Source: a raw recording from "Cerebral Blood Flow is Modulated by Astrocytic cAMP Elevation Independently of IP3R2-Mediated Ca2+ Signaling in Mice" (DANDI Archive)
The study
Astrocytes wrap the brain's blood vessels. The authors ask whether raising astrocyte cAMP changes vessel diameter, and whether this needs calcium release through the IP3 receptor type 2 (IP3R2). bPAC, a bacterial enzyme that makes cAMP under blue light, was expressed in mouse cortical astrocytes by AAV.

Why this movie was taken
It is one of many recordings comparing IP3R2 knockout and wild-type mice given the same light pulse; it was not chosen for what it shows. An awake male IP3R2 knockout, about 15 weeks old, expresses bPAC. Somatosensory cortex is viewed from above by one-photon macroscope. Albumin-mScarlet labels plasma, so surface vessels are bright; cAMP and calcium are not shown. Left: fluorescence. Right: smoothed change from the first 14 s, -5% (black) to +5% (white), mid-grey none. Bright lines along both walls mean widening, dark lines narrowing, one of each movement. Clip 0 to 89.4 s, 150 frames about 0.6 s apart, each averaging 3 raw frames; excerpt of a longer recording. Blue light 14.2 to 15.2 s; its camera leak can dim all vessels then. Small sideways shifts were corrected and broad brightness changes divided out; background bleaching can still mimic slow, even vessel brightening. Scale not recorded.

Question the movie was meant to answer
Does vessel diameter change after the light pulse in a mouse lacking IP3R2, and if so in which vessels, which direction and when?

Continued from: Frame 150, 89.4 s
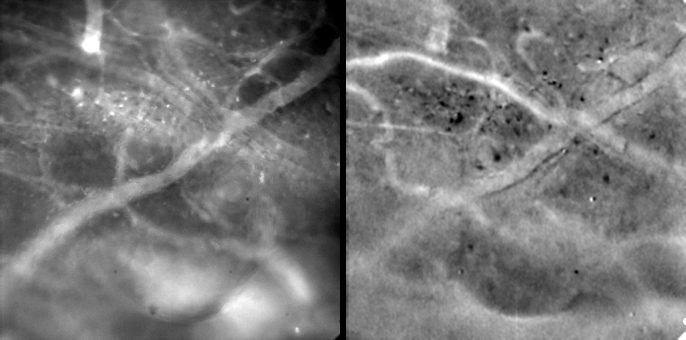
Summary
Smooth muscle sets the calibre of the presumed pial artery, the large trunk, while astrocytes can influence it with signals released from their endfeet. With IP3R2 missing, their main internal calcium release route is absent. The trunk and its branches were already wide at 0 s, regained tone by 1.8 s, contracted by about 3% around 10.2 s and were about 4% wide at 13.8 s, all before light. Just after the pulse they dilated by about 8 to 13%, peaking at 16.2 s and ending by 18.0 s. Smaller dilations followed at 25.2, 30.6 and 33.6 s, and large ones at 57.0 s and at 63.6 to 64.2 s, the last lasting about 5 s. Slight narrowing of 2 to 5% came between, strongest at 68.4 s after the longest dilation.

The presumed veins changed along their whole lumens, probably because the ratio of plasma to red cells varied. Plasma-rich packets ran repeatedly round the loop into the crossing vein, and larger surges passed the artery near 3, 19, 24, 36, 56, 67, 72 and 82 s, with the vein filling again at 89.4 s.

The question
Yes, probably, but only briefly. The presumed artery and its branches dilated within about 1.5 s of pulse onset, peaked at 2 s and recovered by 4 s. In this movie alone, that could be one more swing, because similar dilations occurred at 0, 57.0 and 64 s and slight widening preceded the pulse. However, three other knockout and two wild-type recordings of the same dataset also show a brief dilation peaking at 16.2 to 17.4 s, an alignment very unlikely by chance (p below 0.001), although the wild-type ones are not exceptional individually. A pulse-locked dilation therefore appears without IP3R2. No lasting diameter change followed: mean trunk width stayed within about 1% of baseline from 20 s to the end. The crossing vein showed packets rather than paired wall changes.

The movie answers partly. It cannot show that astrocyte cAMP caused the dilation, because cAMP is not imaged, light alone can dilate arterioles in animals without light-sensitive proteins [PMC5290324], and the flash may arouse the mouse. Locomotion dilates pial arterioles with a similar short latency [PMC7556878]. The same pulse in mice without bPAC would separate these.

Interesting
1. The loop repeatedly delivers plasma-rich packets to the crossing vein, for example at 21.0, 42.0 and 84.6 s, sometimes as a side strip. Two feeders with different red cell content probably alternate in dominance. Transport is fairly certain, its cause less so. Faster imaging with labelled red cells in both feeders would test this.

2. Several veins brighten together, at 2.4, 18.0, 34.8, 55.8 and 66.6 s, suggesting a shared flow disturbance; the crossing vein and the winding vessel rise and fall together (correlation about 0.7). The vein tends to dim while the artery is wide. Brightening 2 to 3 s later is suggestive but not above chance, and the 55.8 s surge came before its dilation. Tracking locomotion, pupil, arterial width and red cell flux together would test it.

3. Bright puncta beside the crossing vein become dark spots in the change image by 36.0 s and more widely by 66.0 and 89.4 s. They may be perivascular macrophages that took up albumin, or autofluorescent deposits, losing signal through bleaching. The fading is likely; their identity is a guess. Macrophage staining, an unlabelled control and varied illumination would test it.

